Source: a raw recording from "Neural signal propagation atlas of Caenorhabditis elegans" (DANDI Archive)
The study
The authors activate single head neurons of immobilized, awake C. elegans with a cell-sized two-photon spot, usually about every 30 s, while imaging the whole head, to measure how activity passes between neurons and compare this with the anatomical wiring.

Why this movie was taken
It is a 59 s excerpt of one of 113 wild-type-background recordings made for the atlas, not chosen for its content. The animal is an L4 larva, strain AML462, with nuclear GCaMP6s (brighter when calcium rises) and the light-activated actuator GUR-3/PRDX-2 throughout its neurons. Left: fluorescence; small spots are neuronal nuclei, much larger blobs probably not neurons. Right: dF/F against the first 8 s, orange up, blue down, saturating at ±88%, each frame averaged with the one before. Pulses: OLLR, 7.6–8.1 s (47% from left, 74% from top of each panel); an unidentified neuron, 38.4–38.9 s (45%, 47%). A ring marks the aim from 3 s before, red during the pulse; a green ring is also present in the last frame. Each frame is a maximum projection of about 25 planes, 2 per second, so depth is lost. Motion and bleaching are uncorrected; movement gives paired orange and blue edges, and a flash only during a pulse may be laser artefact. Scale not recorded.

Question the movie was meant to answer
Does calcium change in the targeted neuron or in other neurons around each pulse, and if so where, when and in which direction?

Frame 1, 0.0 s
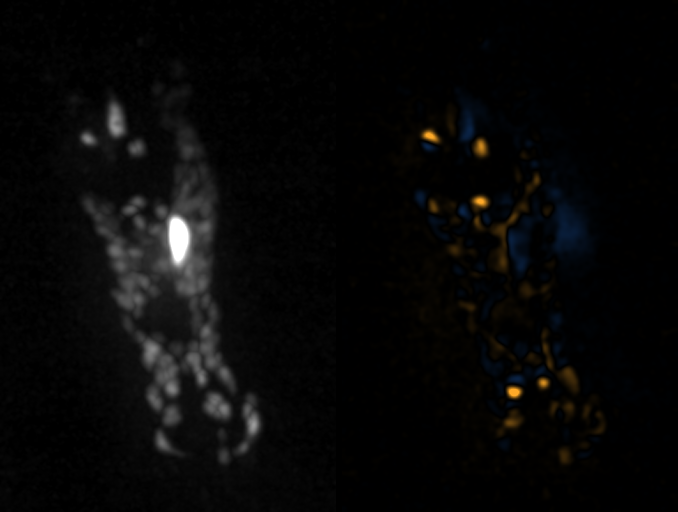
The head nervous system of this immobilized, awake L4 worm is packed into ganglia around the pharynx. Its neurons communicate through chemical synapses, gap junctions and released neuropeptides, mostly with graded potentials. Depolarization opens voltage-gated calcium channels, and nuclear GCaMP6s follows the resulting calcium rise with some delay, so each small spot reports one neuron's activity. The very bright elongated body amid the nuclei is probably not a neuron. GUR-3/PRDX-2 lets a focused two-photon pulse depolarize a chosen cell. The first target is OLLR, known from other work as a glutamatergic, mechanosensory outer labial neuron. The test is whether OLLR's calcium rises and whether other neurons are then excited or inhibited.

No pulse has yet been delivered, so any activity now is spontaneous. Most nuclei lie near their eight-second average, but a few compact ones stand clearly above it: two of the isolated group of three, one at the edge of the central mass, and two in the crowded region where OLLR will be targeted. These neurons may have higher calcium now than over the coming seconds. However, two have decreased-signal crescents beside them, so slight displacement could explain part of their excess, and a single frame cannot show whether calcium is falling.

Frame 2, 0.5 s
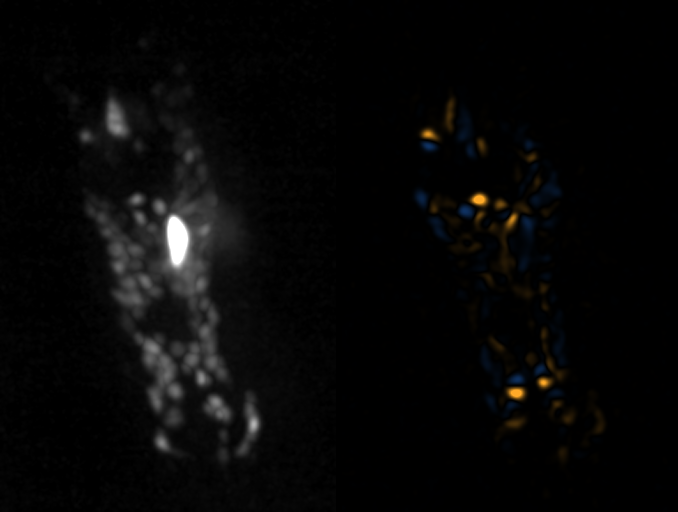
Still before any pulse, the network shows no coordinated change in calcium. The most abrupt change is in the isolated group, where the nucleus nearest the central mass is distinct at first and almost gone half a second later. Nuclear GCaMP6s usually takes longer than this to lose its signal as calcium is cleared, so this neuron probably shifted or was sampled at a different depth rather than being suddenly inhibited. Its excess has shrunk to a weak increase beside a decrease, and the diffuse haze next to the bright, probably non-neuronal body changes over the same interval, which fits that reading. The earlier suggestion that this neuron had raised calcium is therefore weakened.

The compact excesses at the edge of the central mass and in the crowded OLLR region persist, so slowly varying spontaneous activity there remains possible. However, neighbouring decreases leave displacement as an alternative. There is still no evoked response to assess.

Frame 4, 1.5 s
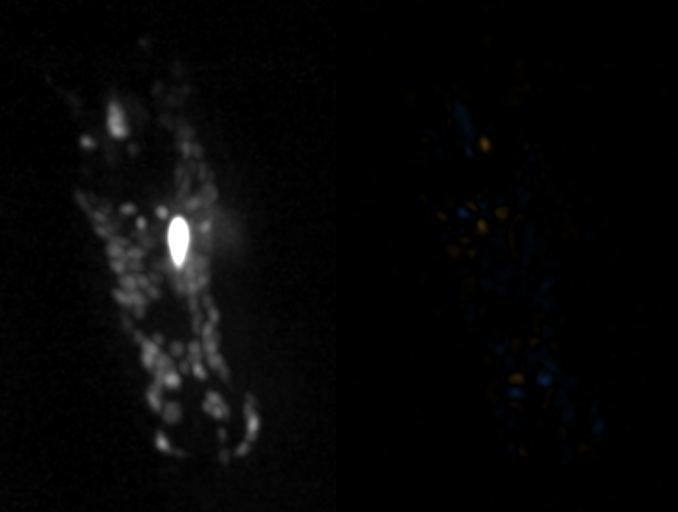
The head tissue is settling after a small deformation, and no neuron shows a convincing calcium change. The nucleus at the edge of the central mass and the bright one in the crowded OLLR region both change position, each moving toward the middle of the head, while the bright non-neuronal body hardly moves. The tissue is therefore deforming unevenly, probably from residual body-wall or pharyngeal muscle activity in this immobilized but awake animal.

Near OLLR, one paired increase and decrease reverses its order and a neighbouring excess becomes a decrease, as expected when nuclei move across their averaged positions. My suggestion that these compact excesses were slow spontaneous activity is thus weakened. The inner nucleus of the isolated group reappears and then dims within a second, again faster than nuclear GCaMP6s normally follows calcium and more consistent with a depth shift. Most neurons now lie near baseline, still before OLLR's pulse.

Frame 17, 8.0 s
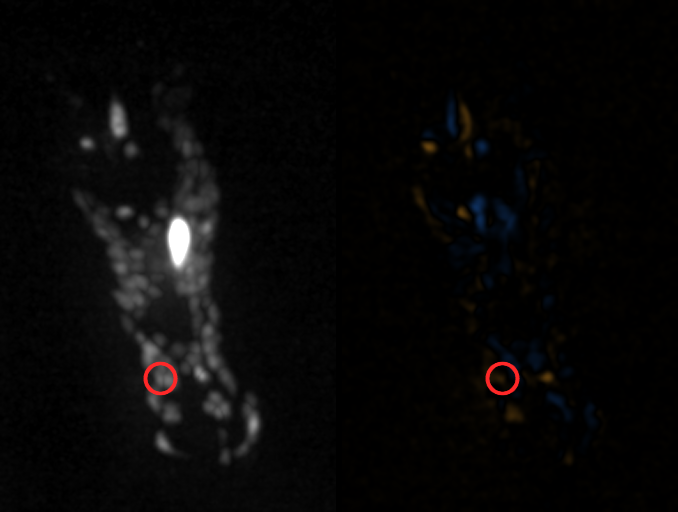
OLLR is now 0.4 s into its pulse and shows no clear calcium rise: only a faint increase inside the targeted area, no stronger than the flicker elsewhere. Light opening GUR-3/PRDX-2, depolarization, calcium entry and nuclear GCaMP6s reporting probably need longer than this. The large round nucleus just beyond OLLR brightens more evenly, without an obvious decrease beside it, but its step up begins at 7.0–7.5 s, at or just before the onset, so it is only a weak candidate response. Of two nuclei inside the aimed area, the inner one has dimmed by about a quarter since 4 s while staying in place, so that neuron was losing signal before stimulation.

The strongest decreases lie next to the bright, probably non-neuronal body, on nuclei that fade where they lie. One has been fading since about 4 s, so OLLR cannot have caused it; the other loses about 40% between 7 and 8 s. Inhibition is possible, but so fast a first step better fits a depth shift. Paired edges in the isolated group show that the head is still deforming.

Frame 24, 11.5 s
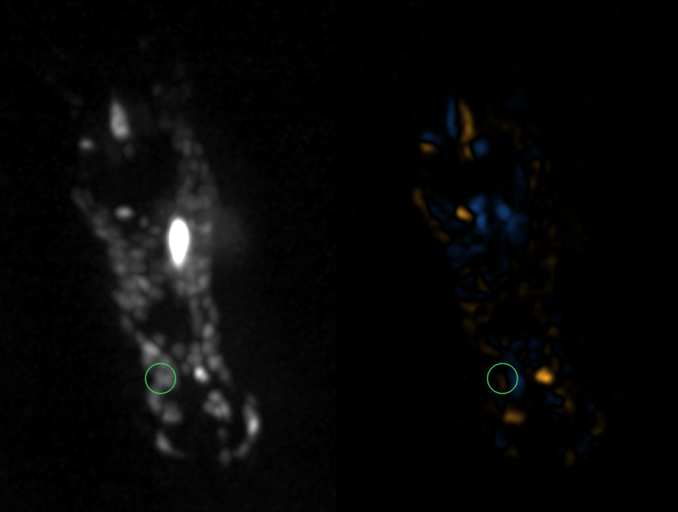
After the pulse, one neuron across the midline space from OLLR shows a convincing calcium rise, while no neuron in the aimed area does. Its compact nucleus was already drifting up before and during stimulation, then brightens over about 3 s to roughly half above its level just before the pulse. No equally strong decrease appears beside it, and this build-up suits nuclear GCaMP6s better than a laser flash or a sudden shift. OLLR may have excited it through synapses or gap junctions, but a spontaneous rise remains possible, partly because of that earlier drift.

The decrease on the inner flank of the aimed area is a whole nucleus dimming in place, now about a third below its level in the first 4 s. Because the decline began before the pulse, it suggests spontaneous calcium clearance or a slow depth shift rather than evoked inhibition. Any depolarization of OLLR may have been too weak to raise nuclear calcium visibly, which weakens a causal link to the other neuron. The large nucleus just beyond OLLR stays modestly raised but fluctuates.

The two decreases near the bright, probably non-neuronal body deepen over these seconds as their nuclei keep fading. Falling calcium is possible, but at least one was fading before the pulse, and slow axial drift could do the same.

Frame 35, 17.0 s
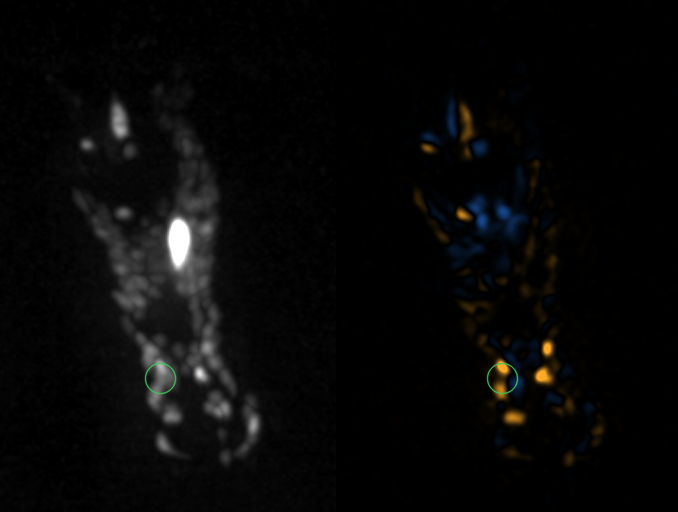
Calcium is now rising in several neurons on both sides of the head, several seconds after the pulse. At the rim of the aimed area, one nucleus brightens from about 12.5 s, is strongest near 14–15 s and then eases. A second nucleus at the opposite rim, on the side toward the central mass, begins to rise by 14 s and is still climbing, having roughly doubled. So large an increase without a matching new decrease is poorly explained by displacement. Cells at the target may therefore have responded late, although the projection cannot show which nucleus is OLLR. The large nucleus just beyond OLLR also rises clearly at about 12 s and stays up, making it a stronger candidate than before.

Across the midline space, the early responder keeps climbing, and a neuron beside it builds from about 14 s, nearly in step with the second nucleus at the target. These two could be a coupled left-right pair or share an input. The spread suggests recruitment through synapses, gap junctions or peptides, but the long lag also allows spontaneous network activity. The nuclei that dimmed near the bright body fade further before levelling off around 16 s, which is slower than a simple sideways shift.

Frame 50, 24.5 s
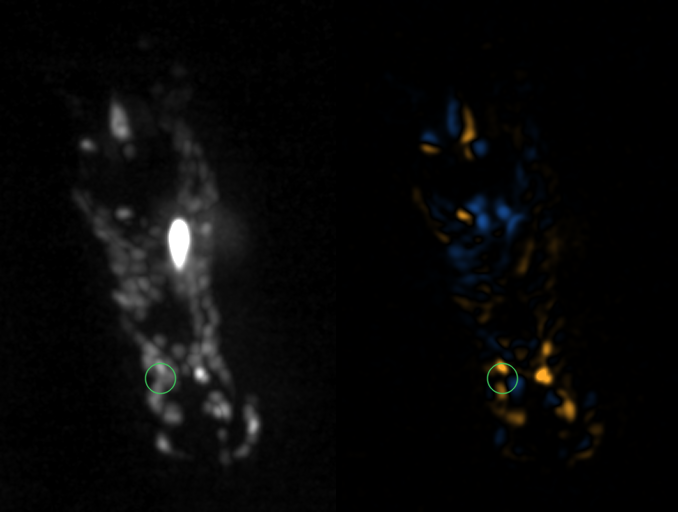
The recruited neurons begin to ease, mostly together, while the early responder holds its calcium high. The neuron that rose last across the midline space and its apparent partner at the target are both highest around 17–20 s, and by 24.5 s each has lost roughly a quarter to a third of its rise. Their parallel rise and early decline keep a coupled pair or a shared input possible, although similar calcium clearance could also look like this. The other target nucleus brightens again near 19.5 s, then declines. The early responder stays high, probably through continuing input or sustained depolarization.

Around 19.5 s the paired edges in the isolated group nearly vanish, so the tissue there is briefly close to its averaged position, yet the target and cross-midline excesses persist. That favours calcium over displacement for these cells.

A further excess grows in the nuclear cluster beyond the early responder. A decrease along its inner side suggests outward movement, but hardly deepens, so late calcium entry remains possible. About 16 s after the pulse, spontaneous activity is equally plausible.

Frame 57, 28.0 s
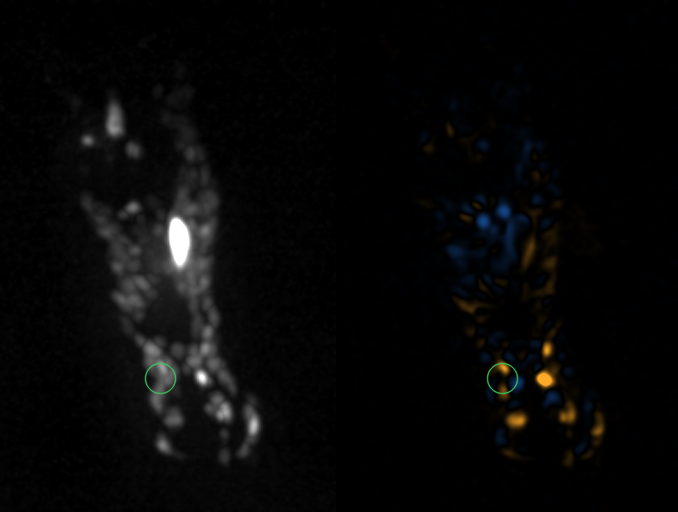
The recruited neurons at the target are quietening while the early responder stays strongly raised, about 20 s after the pulse; then the head abruptly shifts between 27.5 and 28 s, probably through residual muscle activity. By 27.5 s the target nucleus nearer the central mass has lost about half of its rise and the other target nucleus more, before any jerk, so calcium clearance is a reasonable reading. The neuron beside the early responder keeps about two thirds of its rise.

Nuclei of the isolated group jump, while the paired edges there nearly cancel, partly because each comparison blends two frames. The early responder's sudden brighter, rounder excess coincides with this movement, so it need not be a new calcium influx, but its elevation on both sides of 27.5 s supports sustained calcium. The large nucleus just beyond the target also stays elevated. In the cluster beyond the early responder, the late excess shrinks from about 25.5 s.

Two compact decreases near the bright body also survive the shift, as expected for nuclei that dimmed rather than slid sideways; lowered calcium, bleaching or a depth change could underlie them.

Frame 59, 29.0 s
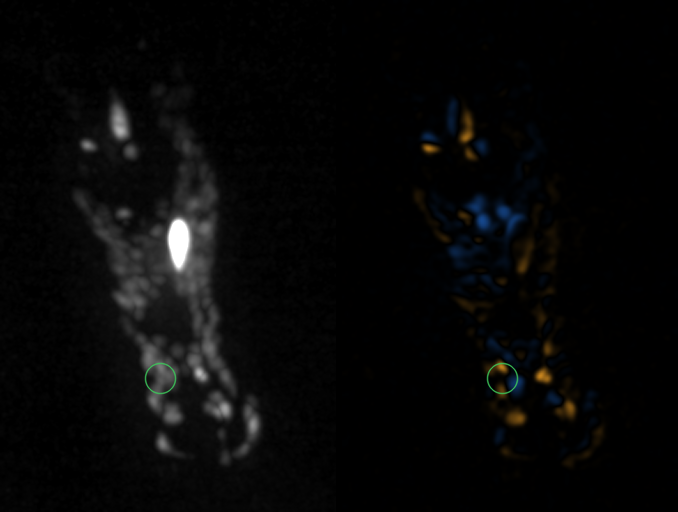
The head has returned from its jerk, with no sign of new coordinated neuronal activity. The displacement was confined to the volume at 28.0 s: nuclei of the isolated group are back near their earlier places by 28.5 s, and their paired edges return at 29.0 s once the two-frame comparison no longer includes the jerk. The group moved in the same direction as its offset in the first half second, while the bright, probably non-neuronal body moves little. A brief residual muscle contraction followed by relaxation is a likely cause.

The early responder loses its sudden extra brightness as the head returns but remains moderately raised. The surge thus probably reflected nuclear position or depth more than a burst of calcium influx. Its remaining signal, like that of the large nucleus beyond OLLR, still fits sustained calcium about 21 s after the pulse. Neighbouring excesses weaken together, again pointing to motion.

The two compact decreases near the bright body persist through the jerk and return, so in-plane displacement alone remains a poor explanation, but lowered calcium cannot be separated from bleaching or depth change.

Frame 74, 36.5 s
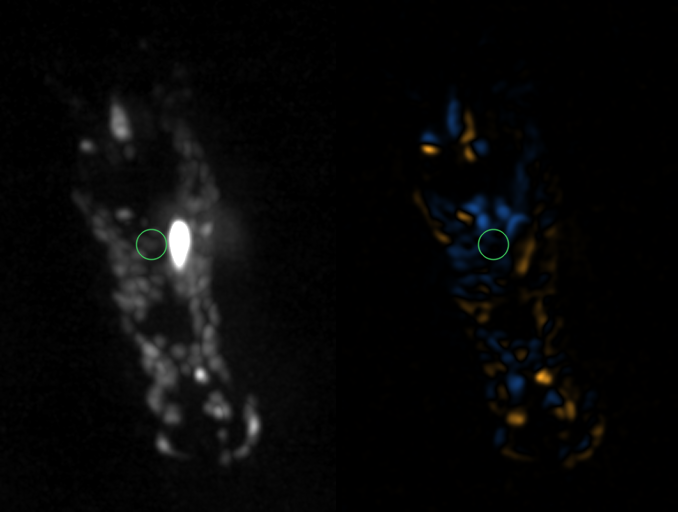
Calcium activity at OLLR's target has subsided while the early responder across the midline space stays active, about 28 s after the pulse. The two excesses in the target area decline steadily after the jerk at 28 s and are nearly gone by 34–35 s. No further jerk accompanies this gradual fall, so calcium clearance is plausible, though a smaller displacement could contribute. The inner nucleus of the aimed area stays dim and fades slightly further. The neuron beside the early responder also declines but is not yet at baseline. The early responder remains bright and strengthens slightly by 33–35 s, perhaps through continuing network input or spontaneous depolarization; it no longer needs the target area to be active. The large nucleus beyond OLLR also stays raised.

The second target, beside the bright, probably non-neuronal body, is still unstimulated and close to its early average. Neurons around it already show steady decreases, so these cannot later be credited to its pulse. Haze beside that body is present in every second volume, as the third nucleus of the isolated group looks faint, which suggests alternating depth sampling rather than inhibition.

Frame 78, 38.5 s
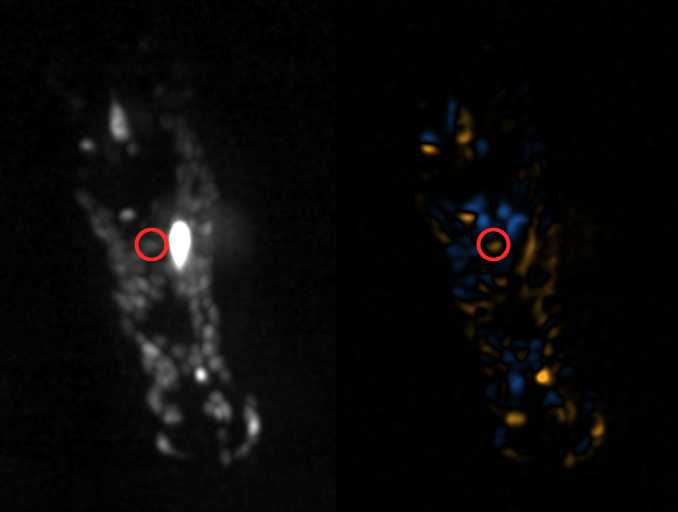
The second target neuron is beginning to brighten, but the rise starts too early to credit wholly to its pulse. Its nucleus is near baseline through 37.5 s, shows a small compact excess at 38.0 s, before the nominal 38.4 s onset, and is clearer at 38.5 s, with no decrease forming beside it. Spontaneous calcium entry or a depth shift could explain the start. Averaging with the previous frame softens the rise, and a volume spanning the pulse onset could include laser light. Evoked calcium entry therefore remains only a candidate, to be judged by whether the rise outlasts the pulse.

The early responder across from OLLR also brightens from 38.0 s, so this second pulse probably did not start that increase; nearby edges change at 38.5 s, so motion may contribute. The decreases around the new target predate the pulse and barely change, giving no evidence of evoked inhibition. Haze beside the bright body alternates between successive volumes, supporting a sampling effect rather than physiology.

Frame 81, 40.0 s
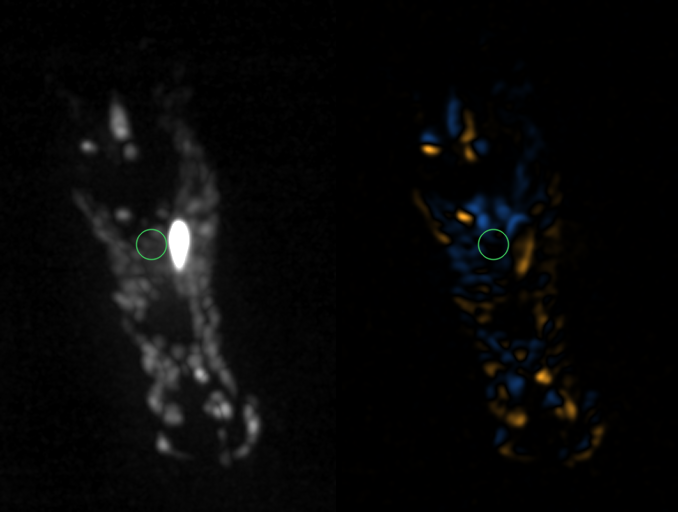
The second target neuron has not held a raised calcium signal: its excess weakens at 39.0 s and is gone by 39.5 s, about half a second after the pulse ends. In the two-frame average, so fast a loss is unlikely to be clearance of a substantial nuclear calcium rise. A laser contribution or brief displacement explains it better, and the start before the pulse favours at least some movement. My candidate evoked response is therefore weakened, though a delayed one could still appear.

The early responder across from OLLR also loses its extra brightness but stays moderately raised. Edges rearrange around it and along the bright, probably non-neuronal body, so small head movement probably made its surge at 38.5 s, leaving a longer-lasting calcium elevation underneath. The decreases around the second target persist from before the pulse, giving no sign of evoked inhibition. No other neuron shows a clear, isolated response.

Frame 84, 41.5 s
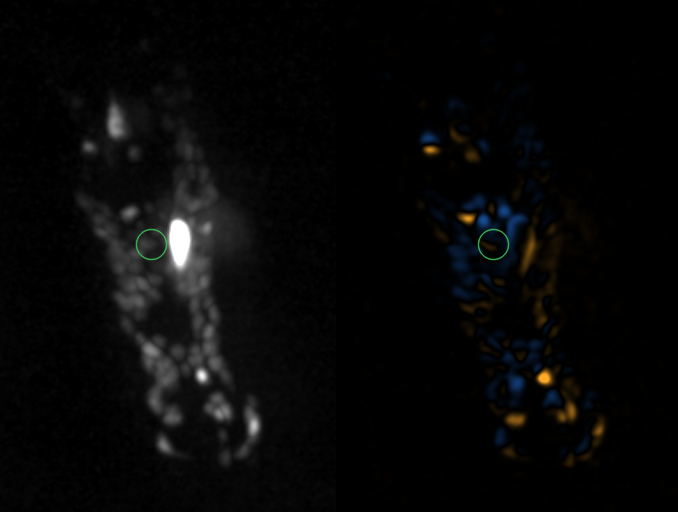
The second target neuron begins to brighten again about 2 s after its pulse, so a slow evoked calcium rise is now a candidate. Its signal was at baseline at 39.5–40.0 s, then the nucleus stands about 40% above its pre-pulse level at 40.5–41.0 s and somewhat less at 41.5 s. The delay suits slow calcium entry reported by nuclear GCaMP6s. The patch is still faint and changes shape at 41.5 s as the head moves, so displacement or a spontaneous rise cannot be excluded.

The early responder across from OLLR appears to brighten again, its compact excess strengthening through 41.5 s. However, its nucleus is brightest at 40.5 and 41.5 s, the same volumes that show haze beside the bright body, and dimmer at 41.0 s between them, so depth sampling explains much of this. Because it was elevated well before the second pulse, a causal link is weak.

At 41.5 s the isolated group's paired edges shrink as its nuclei shift. The decreases around the target persist, with no new inhibition evident.

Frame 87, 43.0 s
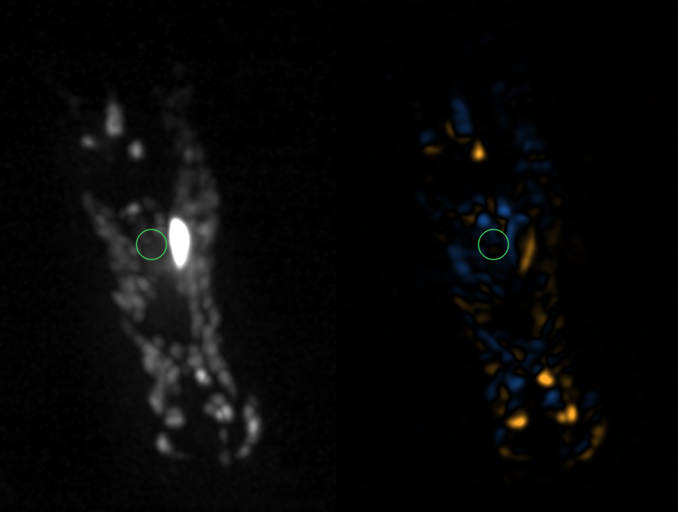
The second target neuron's modest signal is interrupted as the head jerks again, about 4 s after its pulse. Its nucleus stays roughly a quarter above its pre-pulse level through 42.5 s, then drops to baseline at 43.0 s, as a neighbouring nucleus also loses its excess and the isolated group shifts away from the OLLR end. Movement explains these simultaneous changes better than calcium clearance, so the loss does not yet rule out an underlying slow rise.

The early responder keeps a strong excess without a further sustained rise, consistent with maintained depolarization or continuing input. Its nucleus looks brighter at 41.5 and 42.5 s, with the haze, and dimmer at 42.0 and 43.0 s, whereas the inner nucleus of the isolated group does the reverse. Alternating depth sampling therefore explains much of its apparent renewed brightening.

The large nucleus beyond OLLR and a neuron in the cluster beyond the early responder look brighter from 42.5 to 43.0 s. Delayed network activity is possible, but both were already raised and the large nucleus was as bright at 42.0 s, so the jerk and alternating sampling are likelier. The decreases around the second target show no clear deepening.

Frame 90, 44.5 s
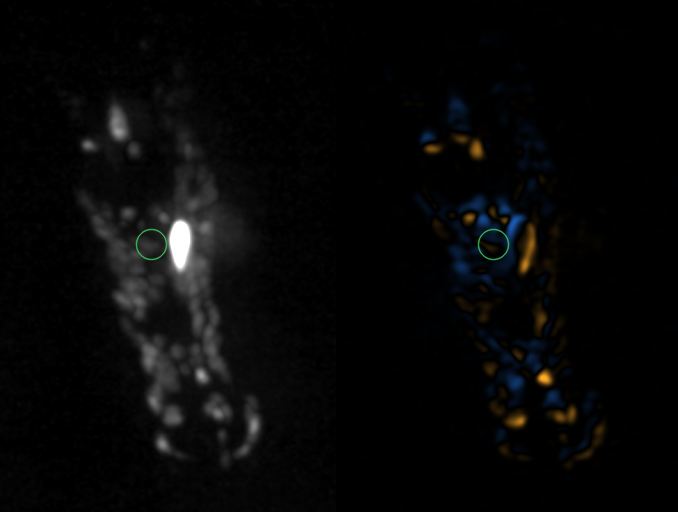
The second target neuron's signal returns once the head settles, about 5.5 s after its pulse. The isolated group is back near its earlier place by 43.5 s, the jerk having lasted a single volume, and the target nucleus is again about a quarter above its pre-pulse level from 43.5 to 44.5 s. A faint excess reappears with it in the aimed area, and edges along the bright body strengthen. Head position, set by residual muscle activity, therefore governed the brief loss; a weak underlying calcium rise is possible, but cannot yet be separated from position.

One of the neurons that had dimmed beside the bright body, close to the target, now regains brightness, about doubling between 42 and 44.5 s. The inner nucleus of the isolated group brightens over the same seconds. A delayed calcium rise is possible, but their shared timing around the jerk makes a depth shift at least as likely.

The early responder stays high throughout, still consistent with sustained depolarization or continuing input. Its nucleus now looks brighter at 43.0 and 44.0 s, without the haze, so its alternation has reversed, as a small depth change could do. The large nucleus beyond OLLR and the cluster beyond the early responder lose part of their recent gain, weakening the case for delayed network activity.

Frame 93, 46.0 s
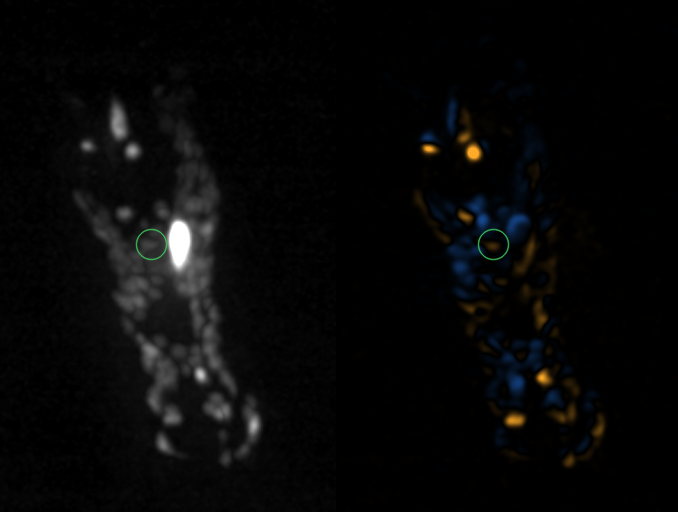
The inner nucleus of the isolated group, nearest the central mass, now shows the strongest excess in the head, about 7 s after the second pulse. It grows over 45.0–45.5 s and becomes compact, with little decrease beside it. Spontaneous or network-driven calcium entry is possible. However, this nucleus is brighter in the haze-free volumes at 45.0 and 46.0 s, so depth sampling contributes; it is also brighter at 45.5 than at 44.5 s, both with haze, so a slower change in depth or calcium probably underlies the flicker. The elongated nucleus beside it moves sideways as the head deforms.

In the second target's area, the faint streak becomes a compact patch on the nucleus, now roughly half above its pre-pulse level, while the excess along the bright body weakens. The two are therefore not tied together by motion, and a slow calcium rise in the target becomes more plausible. The previously dimmed neuron beside the bright body stays brighter than it was before 42 s, so not all of the decreases there are lasting. The early responder stays raised, still consistent with sustained depolarization, and no new inhibition is evident.

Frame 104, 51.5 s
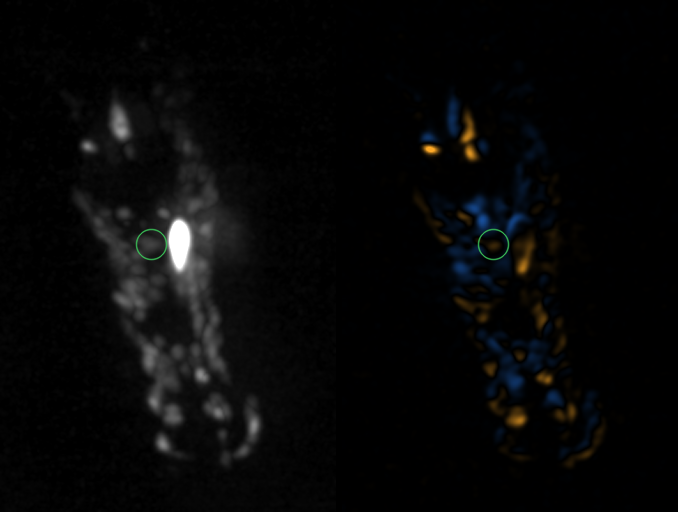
The second target neuron keeps a slow calcium-like rise, about 12.5 s after its pulse. Its nucleus reaches about 80% above its pre-pulse level near 48.0–48.5 s and is still roughly half above it at 51.5 s, while edges along the bright body strengthen and fade independently and most nuclei around the target stay steady. Calcium entry set off by the pulse fits this gradual build-up, but a spontaneous rise is possible, and fluctuations with head position continue.

The early responder across from OLLR looks dimmer at 51.5 s than at 50.5 s, but it dipped similarly near 47 and 49 s and recovered, so this is not clear calcium clearance. The inner nucleus of the isolated group nearly vanishes in the same haze-containing volume, so alternating depth sampling probably contributes. That inner nucleus was bright through 48 s and weaker afterwards, as its excess merged with the shifting edge of the elongated nucleus, supporting changing position or depth over the calcium entry I considered at 46 s.

One of the decreases beside the bright body remains partly lifted through 51.5 s, while its neighbour stays dim, so there is no new inhibition. The large nucleus beyond OLLR stays raised.

